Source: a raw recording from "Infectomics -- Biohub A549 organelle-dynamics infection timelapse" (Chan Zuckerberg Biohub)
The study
Live A549 human lung adenocarcinoma cells carrying fluorescent reporters are filmed on the Mantis label-free and light-sheet microscope, with or without virus. With this marker there are 16 Zika fields (MOI 5, well B2) and 4 uninfected control fields (well A2).

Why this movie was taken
It is one of many fields collected to follow organelles during infection; it was not chosen for what it shows. Left panel: fluorescence, green = SEC61B (endoplasmic reticulum), magenta = pAL17 (viral infection reporter). The archive labels the wells G3BP1; SEC61B is inferred from the plate name and signal pattern. From general knowledge, not the record, such flavivirus sensors are anchored in the endoplasmic reticulum and move into the nucleus once cut by the viral protease. Right panel: phase, one plane, same field. 67 frames, 30 min apart, from 3 h to 36 h after infection; 0.227 µm per pixel. Fluorescence is a projection that may not span the cells' depth, shown at gamma 0.7 and fixed contrast; bright parts can saturate. Bleaching, drift and focus are uncorrected. Fields of one well may overlap.

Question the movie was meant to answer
Do the reporter's location, the endoplasmic reticulum and the cells' shape change over time after Zika virus is added, and if so when and in which cells?

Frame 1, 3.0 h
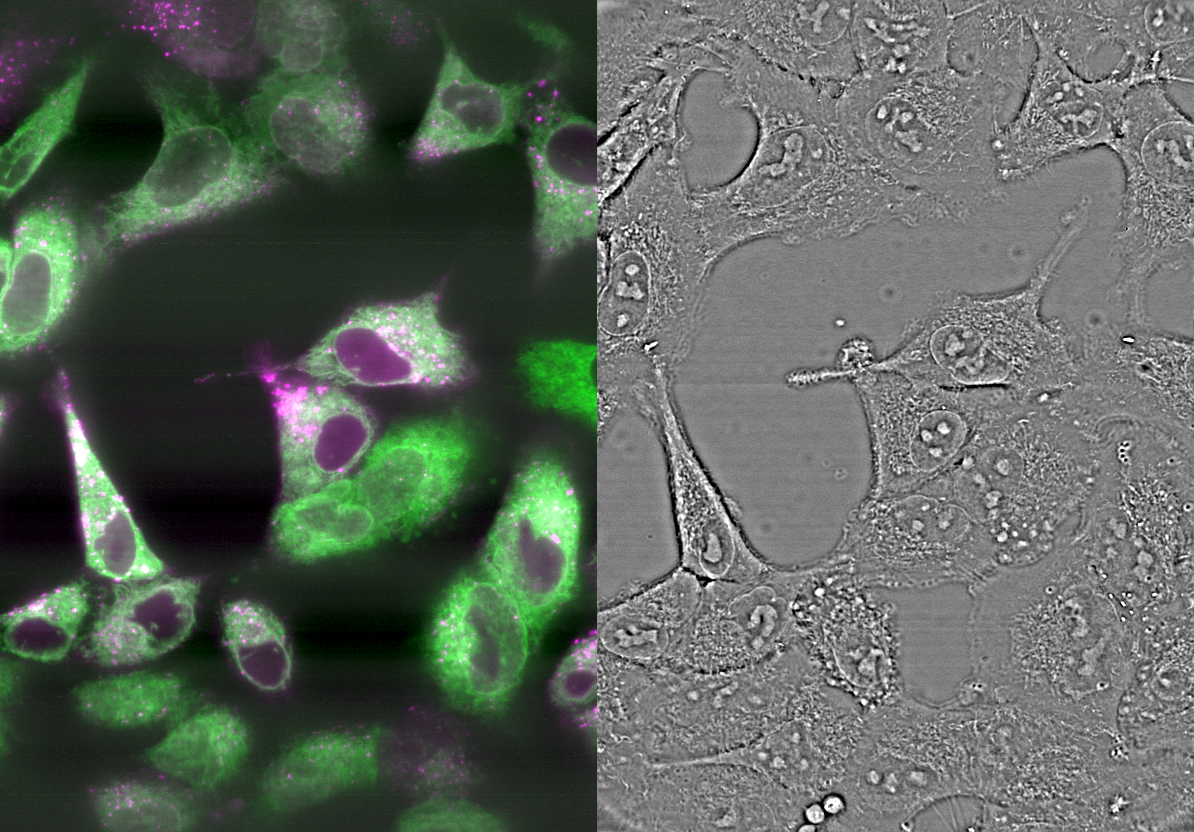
These A549 lung epithelial cells carry SEC61B, a subunit of the translocon through which new proteins enter the endoplasmic reticulum (ER). The ER is continuous with the nuclear envelope, so SEC61B marks a cytoplasmic network and a rim around each nucleus. Zika depends on this organelle: in other work, flaviviruses translate their polyprotein at the ER, cut it partly with the viral NS2B-NS3 protease, and fold ER membrane into replication compartments. The pAL17 reporter should detect that protease, probably by moving from ER to nucleus once cut, so the movie asks when each cell makes active protease and what then happens to its ER and shape.

At 3 h the cells look largely undisturbed. They lie flat and spread around gaps in the monolayer, with clear nucleoli, and their SEC61B forms fine networks and smooth nuclear rims without obvious large condensations. Reporter levels differ widely between cells, and much of the signal sits in cytoplasmic puncta, possibly aggregates or lysosomes. Several nuclei, including those of the two neighbours bordering the central gap, already hold a diffuse, moderate reporter signal. Three hours is early for much viral protease, so this is probably uncut or leaked reporter, and infection must be judged by each nucleus rising above its own baseline.

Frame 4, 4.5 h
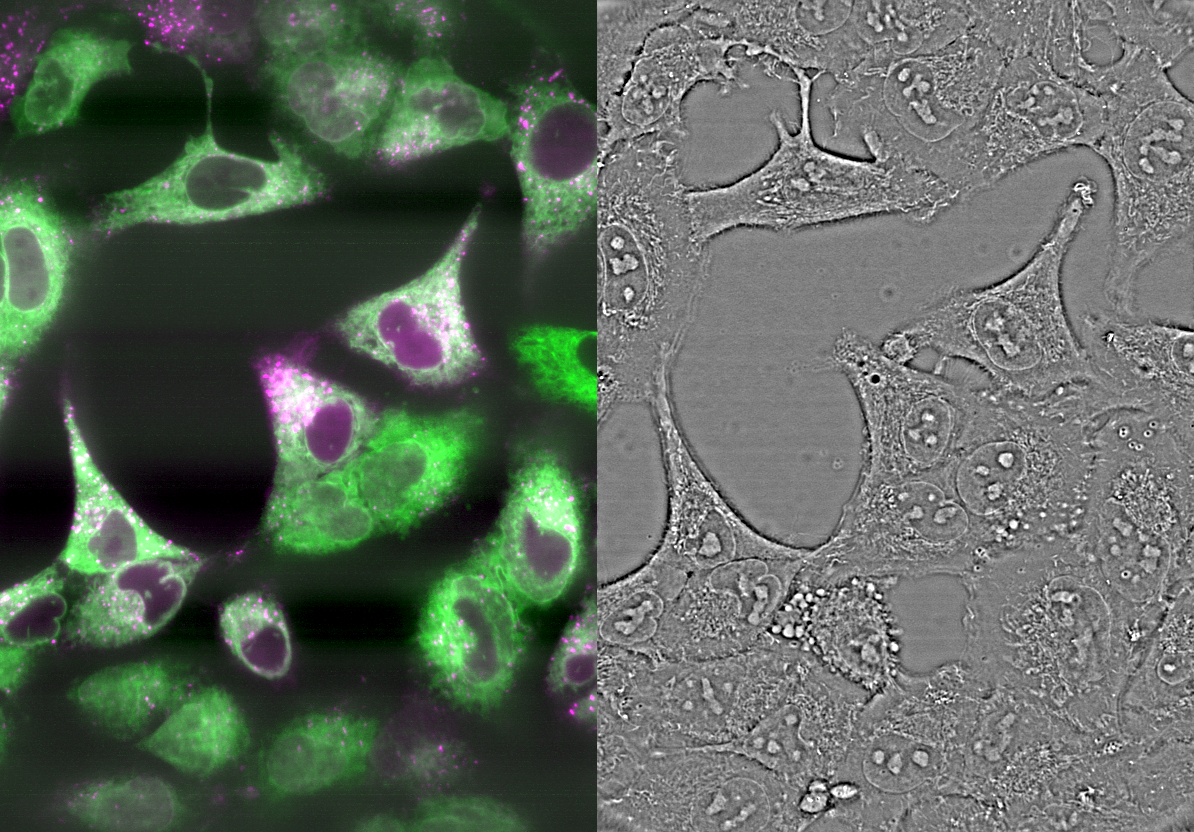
The cells spend this interval crawling and reshaping, with no clear sign yet of viral protease. Of the two neighbours bordering the central gap, the upper one pulls in its rear process, loosens from its partner and lengthens the protrusion on its opposite side. The cell at the gap's upper border withdraws from its neighbours until only a thin, SEC61B-containing strand remains. Such traction and retraction are ordinary for A549 cells at free edges, and several nuclei become notched as they move, probably from cytoskeletal forces.

Reporter in those two neighbours' nuclei stays close to its 3 h level, and pale nuclei stay pale, which supports reading the early nuclear signal as baseline. In the lower neighbour, reporter puncta spread from the tip toward the nucleus, perhaps by transport along microtubules. SEC61B networks and rims remain intact. One compact, granular cell below the gap gathers rounded, bleb-like bodies at its edge, possibly early stress, but its nucleus shows no clear reporter rise linking this to infection.

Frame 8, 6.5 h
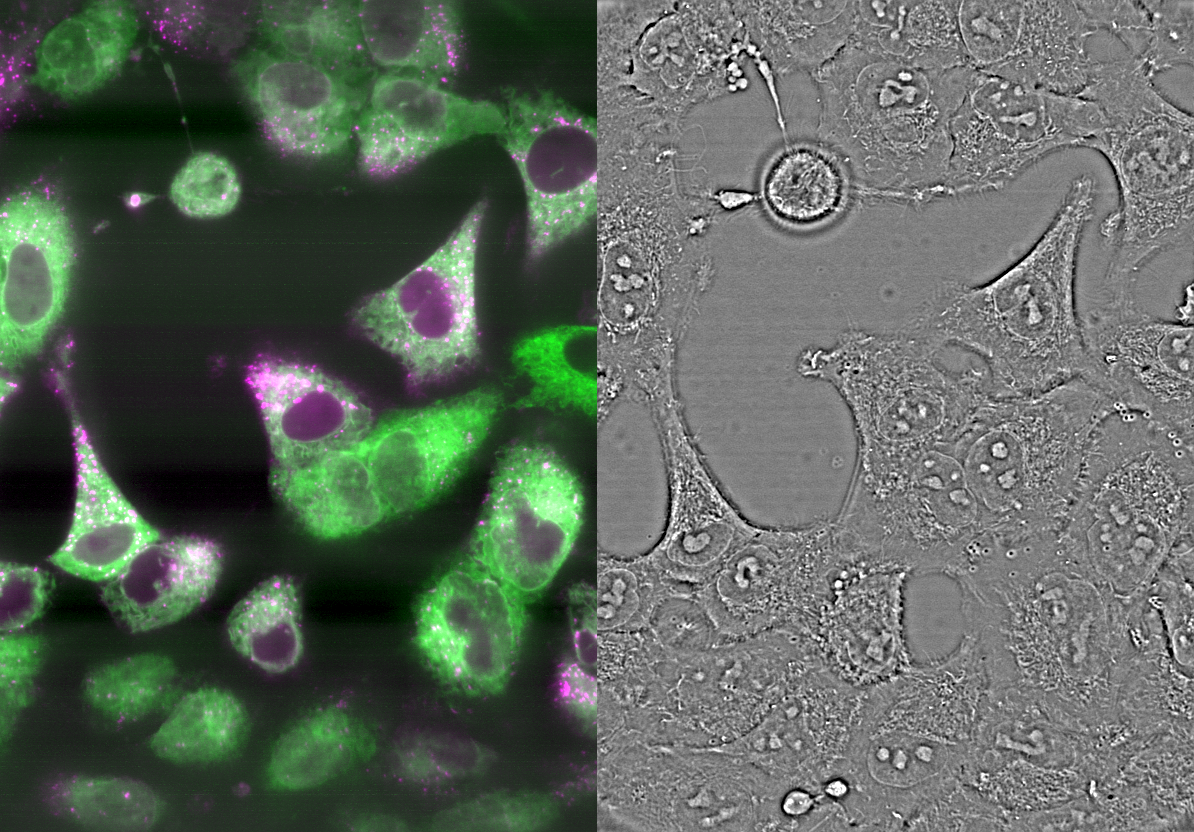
The cell at the gap's upper border enters mitosis, so its rounding is not evidence of viral damage. At 5.0 h SEC61B membranes form a star-like pattern within the nuclear region, as expected when the envelope breaks down and the spindle begins to organise. By 5.5 h the cell is a sphere held by thin retraction fibres, with ER surrounding a slot-like ER-free zone, probably the aligned chromosomes. The slot is unclear at 6.5 h, perhaps because the plate has tilted, and no daughters have separated. One retracted process leaves a reporter-rich blob on its fibre. The withdrawal I called crawling at 4.5 h was probably at least partly the start of this rounding.

The granular cell below the gap loses its blebs and lengthens, so its suspected stress was transient. Reporter in the two central neighbours' nuclei shows no sustained rise, even as one nucleus turns and the other creases more deeply. Their ER remains networked, so protease activity is still not evident.

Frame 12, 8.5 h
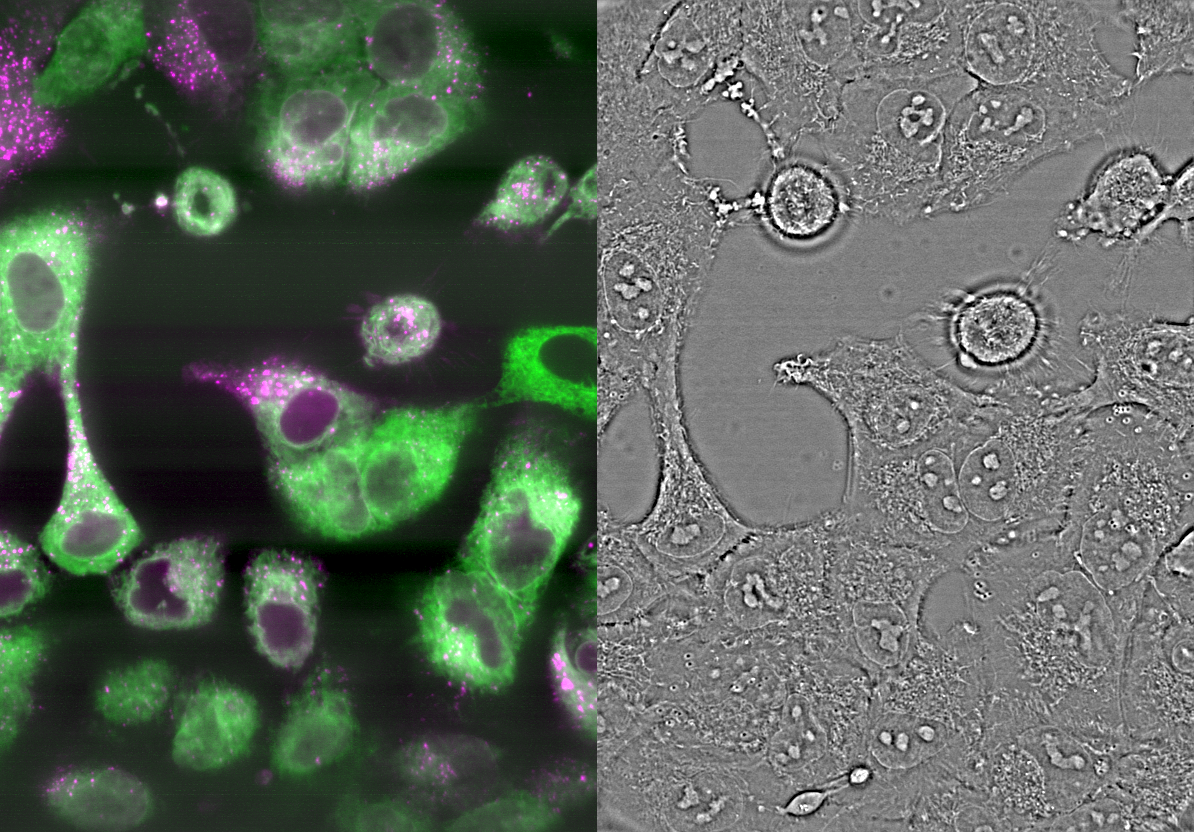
Cell division, not viral damage, accounts for the largest changes here. The cell at the gap's right end rounds by 7.0 h, is furrowed by 8.0 h and has two daughters by 8.5 h, with blebbing, respreading edges and a thin link between them. The upper central neighbour follows: its nuclear envelope folds inward at 7.0–7.5 h, and by 8.0 h it is round, with ER encircling an irregular clear zone. Its nuclear reporter has dispersed, as expected when the envelope opens, so this cell has lost its baseline for judging protease.

The first mitotic cell is still round, with a persistent ER-free centre, some 3.5 h after its star-like pattern, while the right-hand cell finished in about 1.5 h. It is probably delayed before anaphase, perhaps by misattached chromosomes or light stress; a viral cause is possible but unsupported.

The lower neighbour's nucleus holds its level while reporter puncta gather in its lengthening protrusion. Elsewhere reporter brightens only as puncta, without a nuclear rise.

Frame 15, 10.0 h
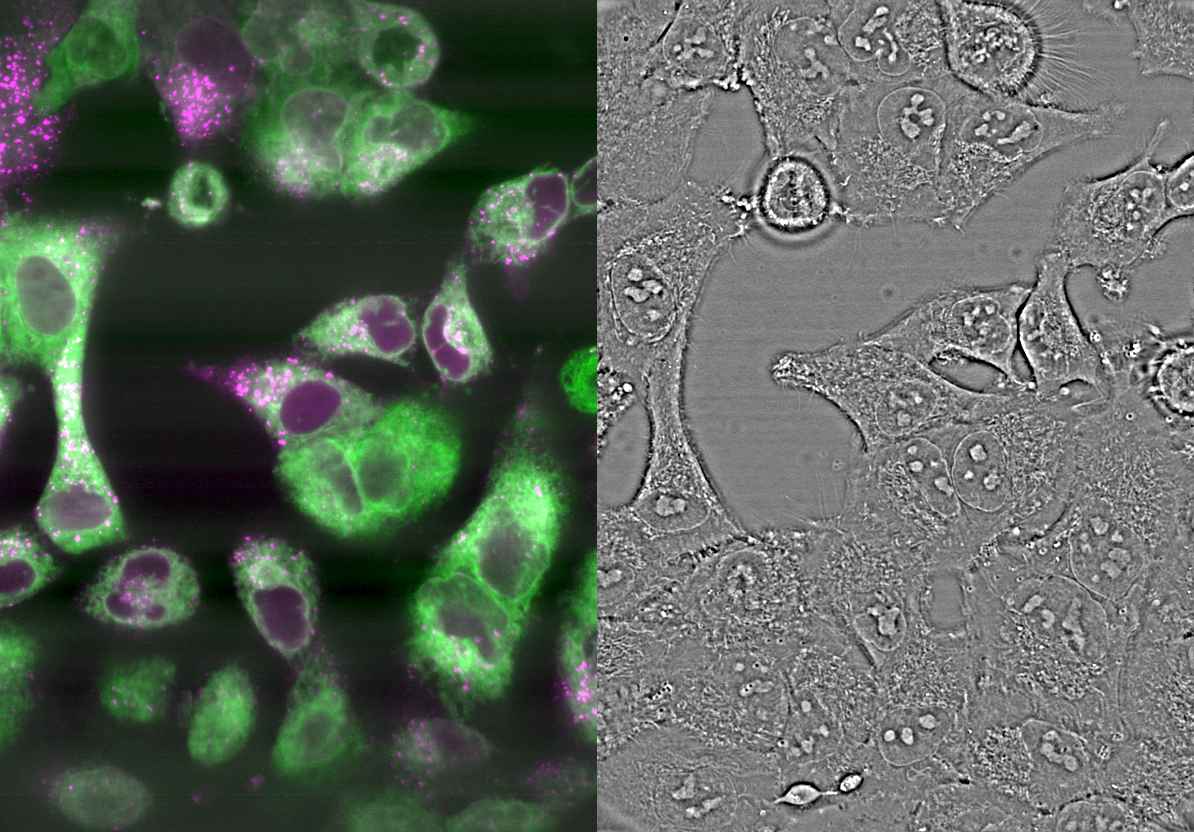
Division still dominates, and it shows that the nuclear reporter can be re-imported. The upper central neighbour splits by 9.0 h, and its daughters' small nuclei are already taking up reporter inside re-forming, SEC61B-lined envelopes. By 10.0 h both daughters have flattened, and their lobed nuclei, crossed by ER-lined folds, hold clear diffuse reporter. A daughter of the earlier right-hand division shows the same refilling. Nuclear signal at this speed probably reflects a soluble pool returning through new pores, not a burst of protease, although any cut reporter would return too. These nuclei now need fresh baselines.

Two more cells enter mitosis. In the SEC61B-rich cell to the right, ER invades the nuclear region at 9.0 h and the cell then rounds; a cell in the upper group is round by 10.0 h, with retraction fibres. The first mitotic cell remains undivided some 5 h after its star-like pattern, strengthening the case for mitotic delay. The lower neighbour's nuclear reporter stays roughly steady, and interphase ER remains networked.

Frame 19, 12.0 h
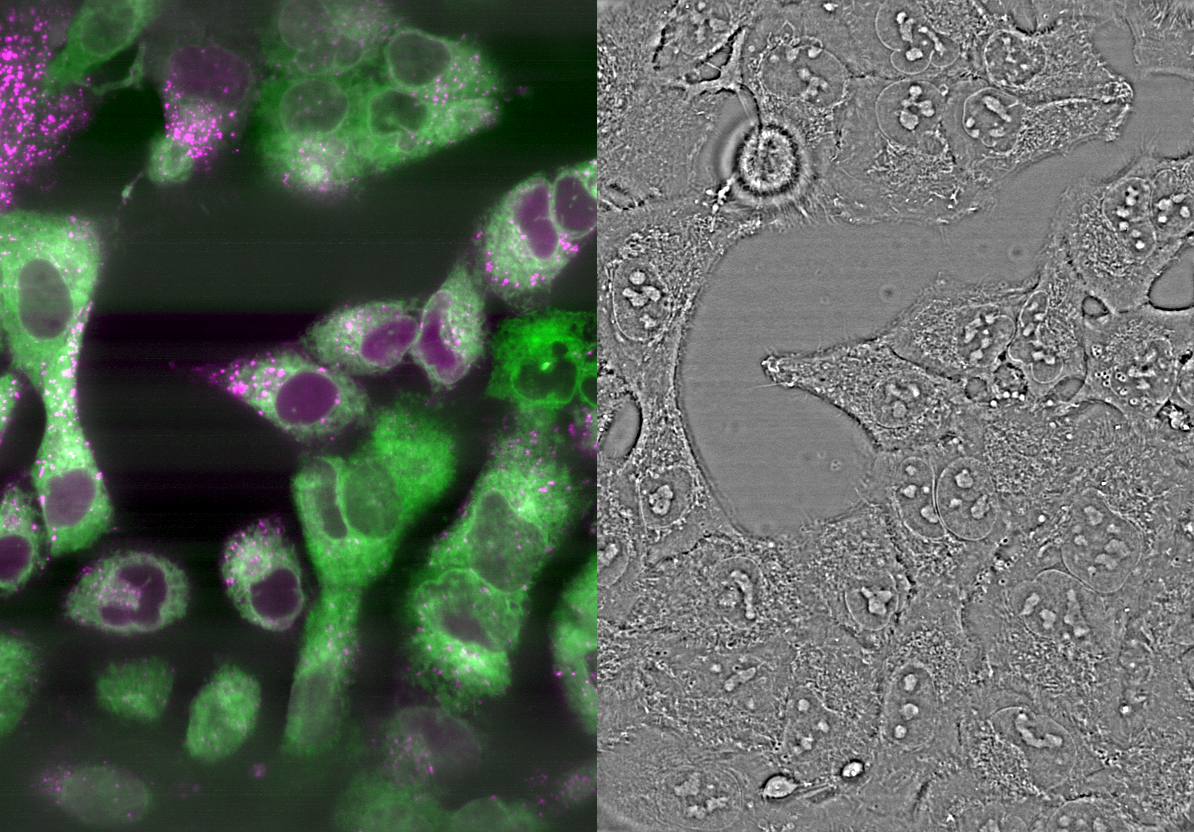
The cells are mostly finishing division and re-forming contacts, and no nucleus yet gives a convincing protease signal. The SEC61B-rich cell on the right leaves mitosis. It is compact at 10.5 h, ER-free nuclear areas reappear by 11.0 h, and by 12.0 h its ER has spread into a fine network around deeply indented or paired nuclei. These nuclei stay almost reporter-free, so refilling after mitosis seems to follow how much reporter each cell carries. The rounded cell in the upper group also respreads with a visible nucleus; its sister is not evident and may lie outside the field.

The ER itself gives an earlier hint. In one interphase cell of the upper group, SEC61B gathers into a compact patch beside the nucleus by 11.5-12.0 h while that nucleus stays pale. This could be the start of a replication compartment, or ordinary ER crowding around the centrosome.

The upper central neighbour's daughters touch again, and their nuclear folds partly smooth out while reporter stays steady. The lower neighbour's nucleus also holds its level. Below them, cells extend toward each other and close a small monolayer gap.

The first mitotic cell remains round some 7 h after its star-like pattern. By 12.0 h it is out of focus, so its chromosome zone cannot be judged.

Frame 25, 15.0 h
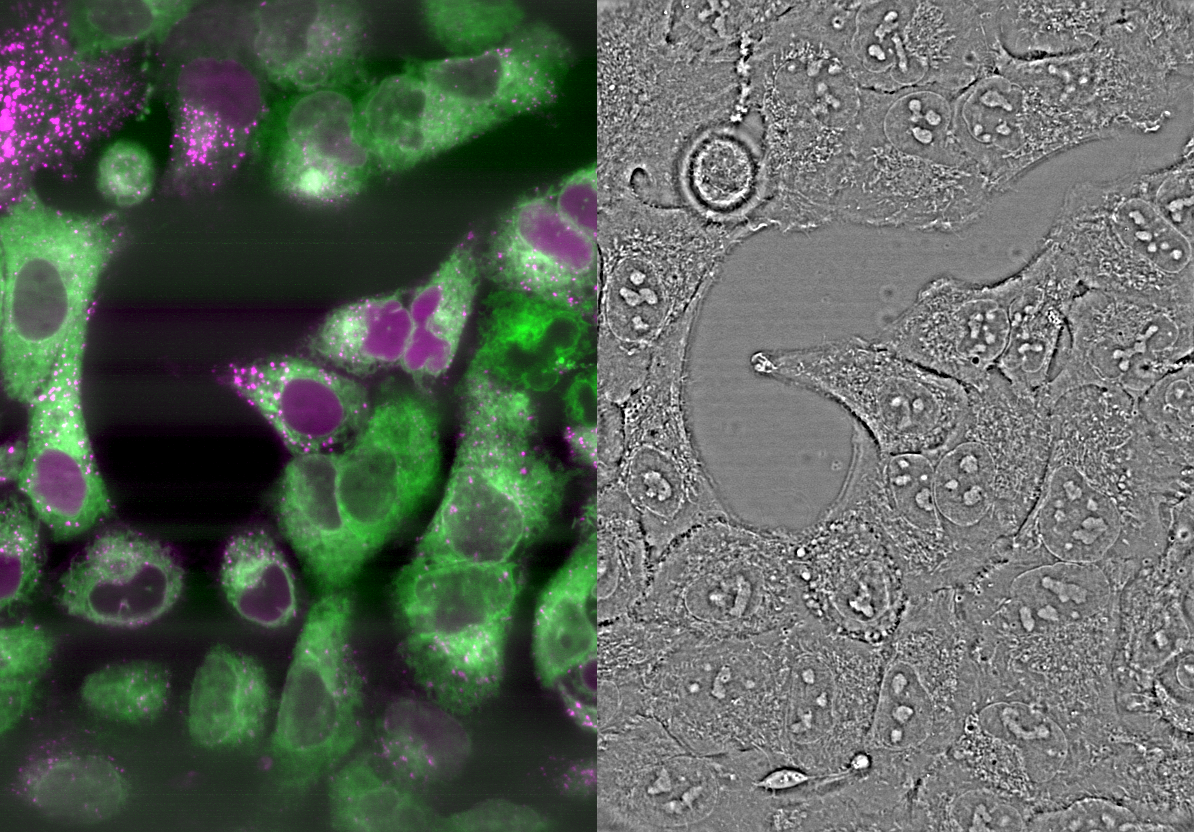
The reporter now rises in some nuclei and not others, giving the first candidates for protease activity. The daughters of the upper central neighbour, the pair from the right-hand division, and the lower of the two cells that abut end to end along the gap's left side all fill gradually with diffuse reporter. The upper central daughters only regain about their mother's level by 15.0 h, so they could still be completing import. The right-hand pair already holds over twice its mother's nuclear level, and the left-side cell has not been seen dividing, so these rises fit cleavage better. Renewed expression could also contribute. The lower neighbour changes little.

The daughters' earlier nuclear smoothing was temporary: from 13.0 h one nucleus constricts into lobes, perhaps from cytoskeletal force or imperfect envelope reassembly. The two cells along the gap's lower border keep dim nuclei while SEC61B concentrates in each nuclear hollow, most clearly in the right one. Flavivirus infection can gather ER this way, but so can ordinary crowding around the centrosome. The right one, the granular cell that formed blebs at 4.5 h, is again ringed by bleb-like beads by 14.0 h.

The first mitotic cell remains spherical about 10 h after its star-like pattern, its tether reduced to beads; it shows no clear division and may be dying.

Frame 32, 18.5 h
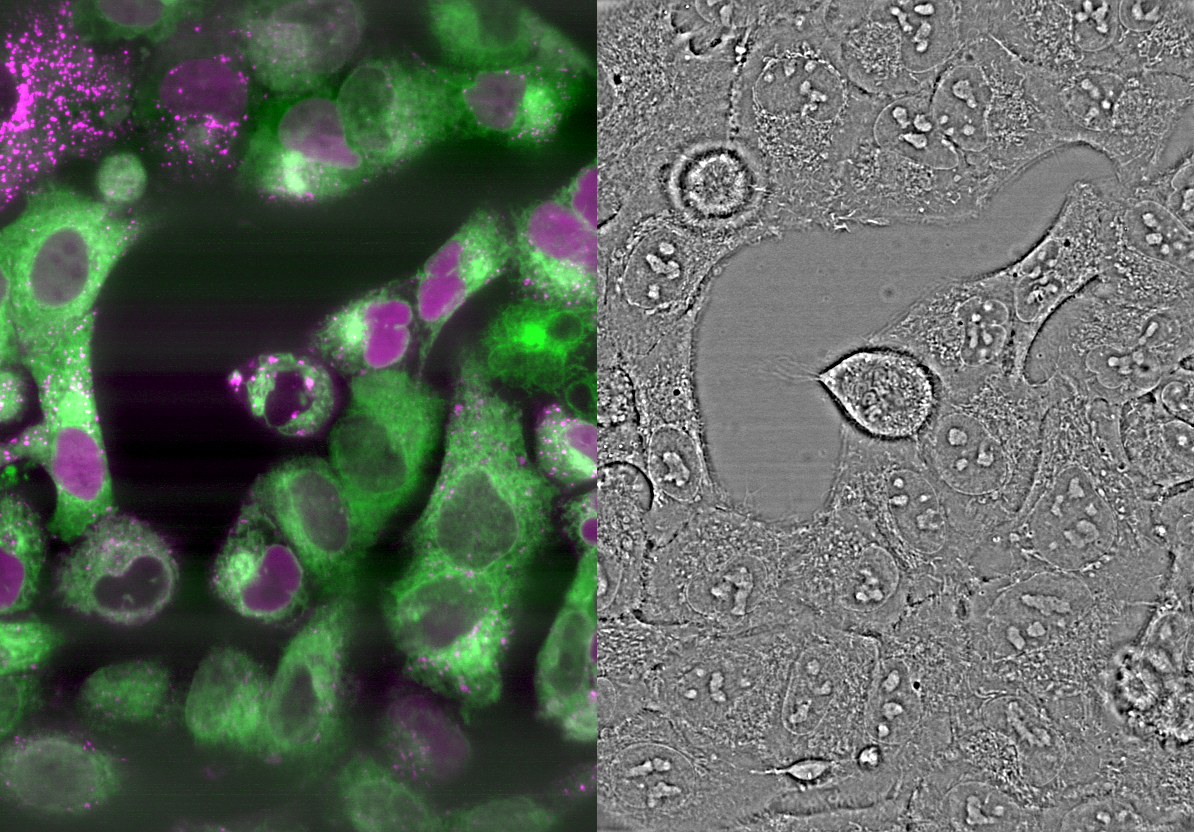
Protease activity now looks probable in individual cells. The right-hand cell on the gap's lower border has a nucleus that is dimmest at 12-14 h; its diffuse reporter then about doubles by 18.5 h, passing its own early level only from about 17.5 h, without rounding or dividing. SEC61B gathers into a denser knot in its nuclear hollow, as expected if replication membranes are remodelling ER. The knot came first, and its left neighbour has a similar hollow but a still-dim nucleus, so ER shape alone does not identify infection. Two cells in the upper group also gain nuclear reporter beside dense SEC61B; in one of them the ER patch preceded the rise by about 4 h. The lower cell on the gap's left border brightens further, and the upper central neighbour's daughters now exceed their mother's nuclear level, more than re-import of an inherited pool should give.

The lower neighbour enters mitosis: its nucleus folds inward at 18.0 h, and by 18.5 h the cell is round, its nuclear reporter dispersed and ER surrounding a clear zone. The SEC61B-rich right-hand cell also condenses its ER, yet its nuclei remain almost reporter-free; low reporter expression could hide cleavage there. The first mitotic cell stays round and undivided.

